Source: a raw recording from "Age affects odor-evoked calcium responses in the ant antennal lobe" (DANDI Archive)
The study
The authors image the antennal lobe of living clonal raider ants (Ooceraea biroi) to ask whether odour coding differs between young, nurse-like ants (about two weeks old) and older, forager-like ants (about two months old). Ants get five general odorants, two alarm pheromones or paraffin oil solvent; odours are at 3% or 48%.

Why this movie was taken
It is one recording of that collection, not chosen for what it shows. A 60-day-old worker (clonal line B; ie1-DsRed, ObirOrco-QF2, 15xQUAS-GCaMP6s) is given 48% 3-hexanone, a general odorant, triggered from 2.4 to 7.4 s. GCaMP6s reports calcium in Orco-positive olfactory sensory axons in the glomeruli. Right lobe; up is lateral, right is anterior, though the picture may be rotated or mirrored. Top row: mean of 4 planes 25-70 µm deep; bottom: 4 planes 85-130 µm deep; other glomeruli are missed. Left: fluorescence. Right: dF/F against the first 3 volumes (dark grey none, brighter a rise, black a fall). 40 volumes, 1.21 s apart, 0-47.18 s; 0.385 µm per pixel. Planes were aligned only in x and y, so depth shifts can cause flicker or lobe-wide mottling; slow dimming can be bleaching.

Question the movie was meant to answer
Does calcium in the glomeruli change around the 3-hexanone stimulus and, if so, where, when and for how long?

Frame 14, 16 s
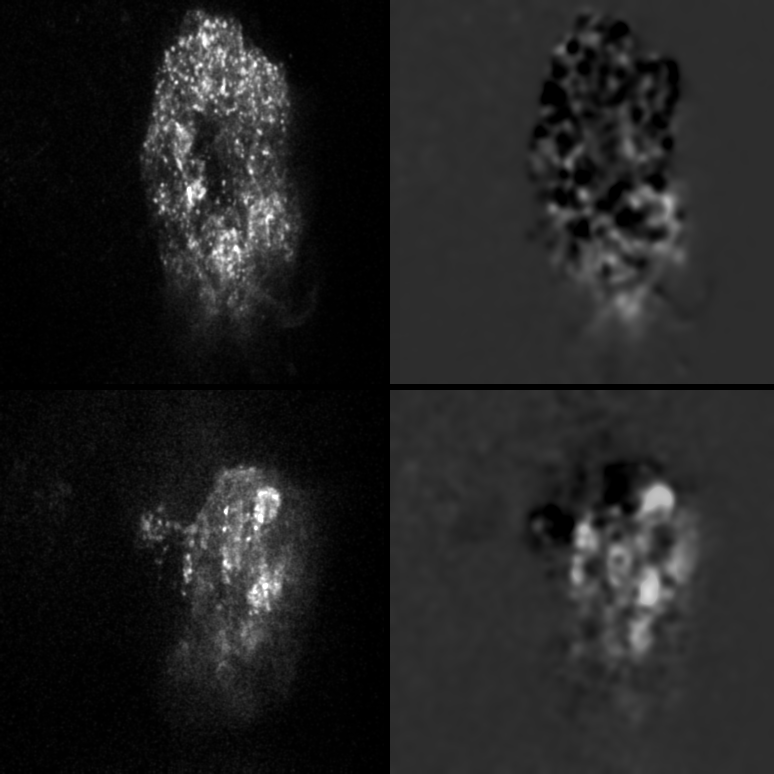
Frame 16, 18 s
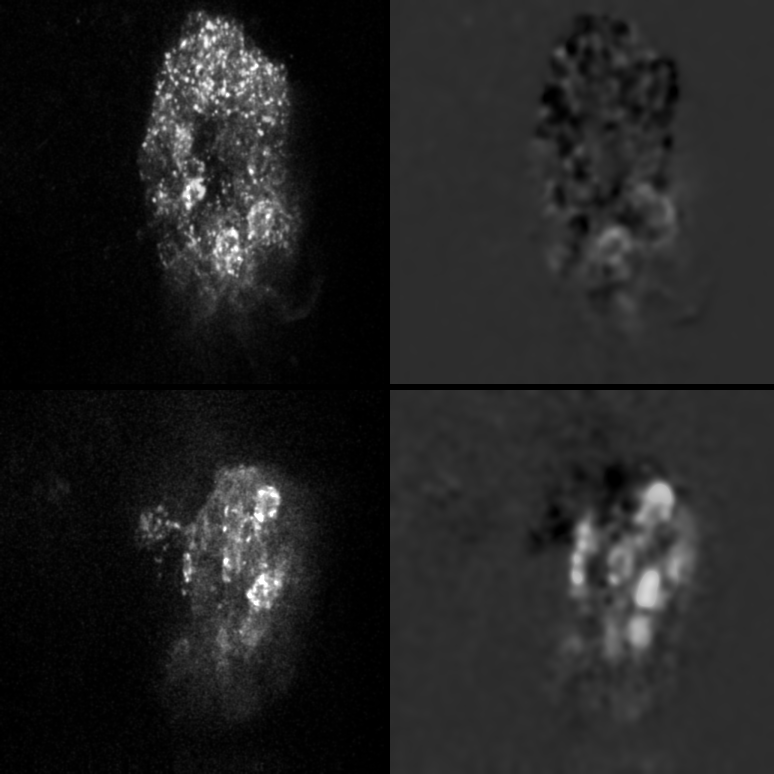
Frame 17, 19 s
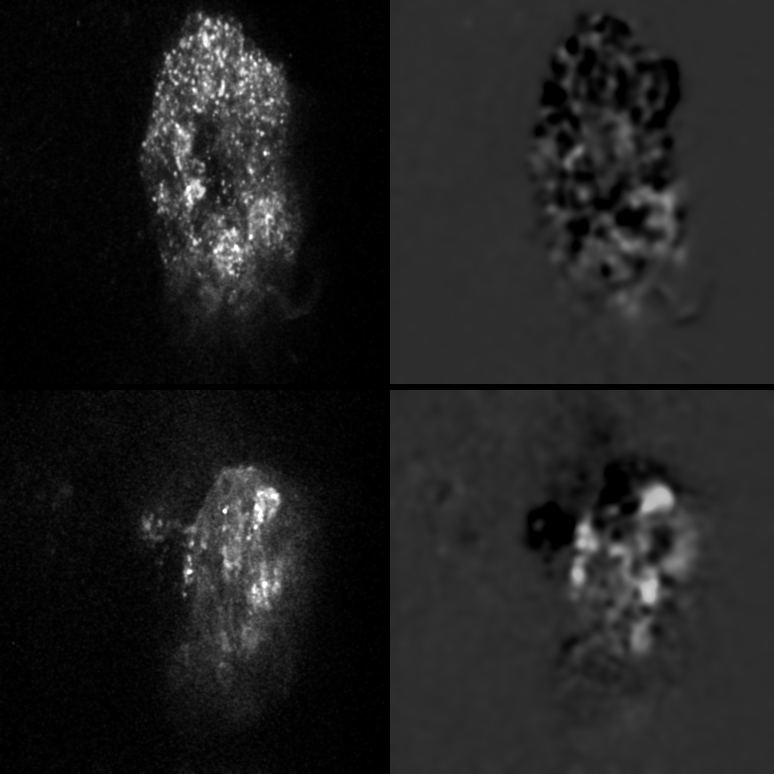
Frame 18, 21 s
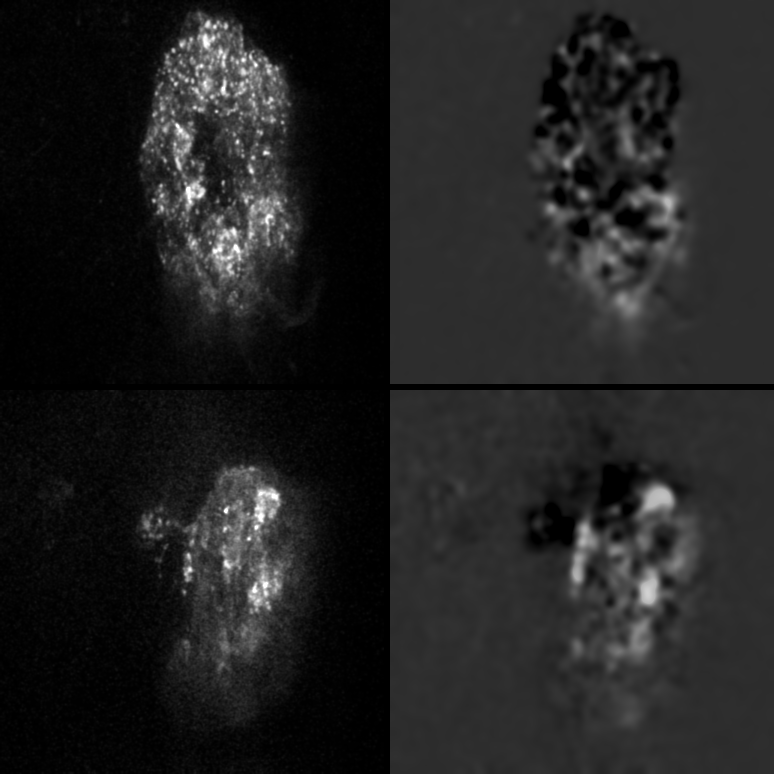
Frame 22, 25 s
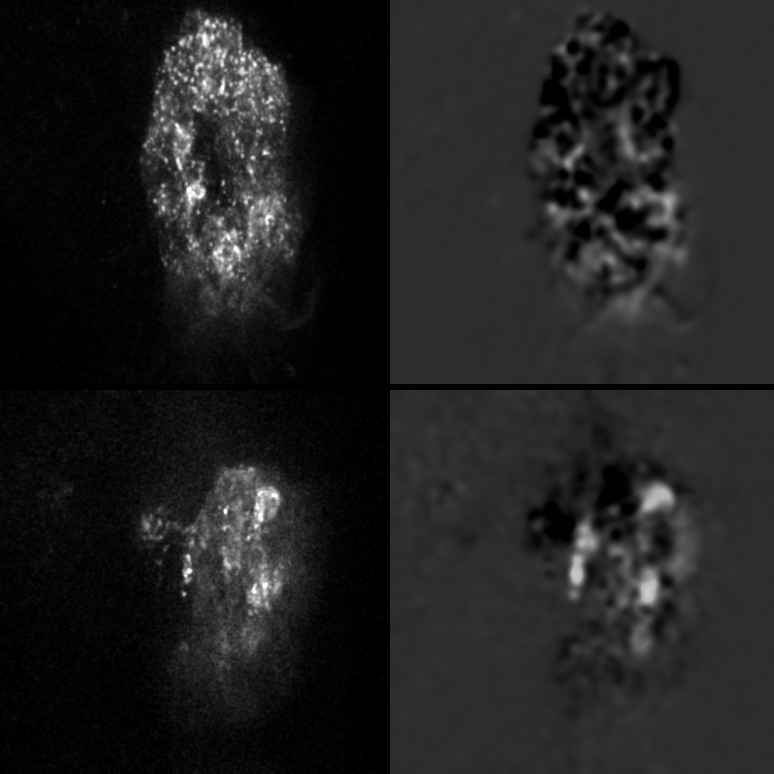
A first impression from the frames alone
Late, sustained calcium rise confined to one beaded terminal row, with a time course unlike any other input. Frames: the row is faintly visible from the start, begins to brighten near 15 s, reaches about twice its baseline by 31 s and stays there to 47 s while both anterior inputs clear. It keeps growing at 17-18 s as the section nears its original depth, and stays bright through the 19, 29 and 39 s slips. In the near-baseline view at 47 s it is brighter than in the one at 18 s, which a depth offset does not easily explain. Inference: slow calcium entry in one axon population. Candidate causes are a delayed or tonic response, spontaneous activity, sensitisation after odour, or calcium loading from light or damage. Its late onset makes a direct 3-hexanone response doubtful, and the earlier notes report that it behaves differently in other trials of this ant.

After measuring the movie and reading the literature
One ant smell input drifts independently of odour
In one ant's smell centre, a small string of nerve endings slowly doubled in brightness well after an odour puff while its neighbours did not, and in two other recordings of the same ant that string faded or brightened at different times, so its brightness did not simply follow the odour in these three trials.

What could not be tested comes first: there was no calcium-insensitive channel, solvent trial, single-plane data or trial order. The claim is limited to one structure in one ant, in three trials.

A small beaded string of sensory terminals at the posterior edge of the deep lobe behaves unlike the other resolved inputs. After 3-hexanone the anterior glomeruli rise from about 6 s and decay. The string stays near baseline until about frame 12, steps up at frame 13 (14.5 s), reaches twice baseline by 31 s and stays there. Four of five beads rise together; the fifth rose earlier and is probably a separate input. Its end-to-start ratio, 1.78, exceeds all 532 row-sized windows elsewhere (maximum 1.41).

A depth slip at frame 6 is the main threat. The frames closest to the original depth show the row at 303-312 against about 180, and early and late frames sharing the slipped depth differ about two-fold. However, a regression on three motion measures explains 67% of the trace, because motion and rise share a slow trend. Each picture is also a mean of four planes 15 µm apart, aligned only in x and y: a local warp in depth could change a thin row's brightness. Averaging cannot easily create the early rise in the alcohol trial, when depth was steady, but single planes are needed to close this.

The late rise repeats in 0 of 2 other trials of the ant, yet the row is present and changes slowly in both. In the second 3-hexanone trial it falls to 0.59, below all 498 other windows. In the 4-methyl-3-heptanol trial it rises 1.33-fold by frames 4-5, above all 483 windows, before the anterior glomerulus responds, then falls back to 1.18. Some beads there hardly change. A reproducible 3-hexanone response is contradicted; a history-dependent one is not.

Seen: a local fluorescence change with three different time courses. Inferred: slow, largely odour-independent calcium in one axon population. Injury or light loading remains possible, though the signal falls under continued scanning in two trials. The row was not identified in three other ants; one has a different, motion-contaminated late patch.

The source paper uses a frame 9-14 peak window, which would largely miss this event, and its text does not mention it. The nearest paper opened, as an abstract, reports spontaneous calcium activity in developing sensory neurons of this species; fly sensory axons show post-odour activity. What is left is an adult, single-structure case in one ant: a new case of a known kind. It cautions that a pre-odour baseline can differ between trials.

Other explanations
1. Delayed, prolonged or history-dependent odour response (about 20%). For: the main rise follows the odour, and a shallow patch in another old ant given 3-hexanone begins to rise near 17 s. Against: 1 of 1 repeat 3-hexanone trials of this ant declines. The row starts that trial bright (about 390), which a carry-over from an earlier trial could explain; the order is unknown.
2. Laser, dissection or damage-related calcium loading of injured axons (about 10%). For: bright beads at the lobe edge, after surgery. Against: the signal falls under continued scanning in two trials. Not testable here.
3. Depth or lateral motion, or a local warp, bringing a bright structure into the section (about 7%). For: the slip at frame 6, fast dips at frames 17, 25 and 33, and R2 0.67 for motion indices. Against: depth matching, and the early alcohol-trial rise during steady depth.
4. Valve or air-flow mechanosensory response (about 3%). For: the alcohol-trial rise begins at the trigger. Against: no such rise in two 3-hexanone trials; Orco neurons are not expected to be mechanosensory (established knowledge).
5. Display or dF/F artefact: excluded. The change is in linearised fluorescence, no frames are repeated, and clipping only hides brightness.

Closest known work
Nearest paper I opened: PMC13733831 (abstract only): spontaneous calcium transients in GCaMP6s sensory neurons of developing Ooceraea biroi, slower with longer events by mid-metamorphosis. Same species and indicator. Left as new: a single axon structure in a 60-day adult, changing over tens of seconds, in 1 ant.
- PMC11265976 (opened): same data; slower decline of 3-hexanone responses in old PGb. That is odour-locked, unlike this row.
- PMC5960692 (opened in passages): Drosophila sensory axons have on, off and prolonged post-odour responses. Same: activity after the stimulus. Differs: those patterns were reproducible over trials of an odour; here two trials differ. It cites Galán et al. 2006 on spontaneous correlated glomerular activity (not opened).
- PMC6581506 (abstract in search only): sustained sensory-terminal calcium in Drosophila, odour-driven.
- PMC10299490 and PMC3825135 (abstracts in search only): honeybee lobe activity or background activity without odour; the second concerns output neurons.
- PMC2841603 (search only): odour maps in Camponotus.

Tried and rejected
- Pure depth shift: judged unlikely from depth-matched frames, not from regression, which is ambiguous (R2 0.33 with two indices, 0.67 with three).
- Reproducible 3-hexanone response: rejected by the opposite slope in 1 of 1 repeat trials.
- General lobe trend: rejected by window and pixel searches.
- Late-rise search in the other five movies: no deep patch met the criterion. Several shallow patches in rec_16042975 rise after frame 22 as shallow-panel correlation falls; probably motion. rec_16040599 declines are lobe-wide; bleaching or drift.
- Slow falls are not unique to the row: in rec_16042975 two other deep patches decline to about 0.62.
- A shallow patch in rec_16046473 rises from about 550 to 870-960 after 17 s and ends near 640 with flat neighbours; extremes coincide with depth jumps, so only a possible second case.
- Homologous row in 3 other ants: could not be assigned.
- Projection test: needs single planes, which were not available.

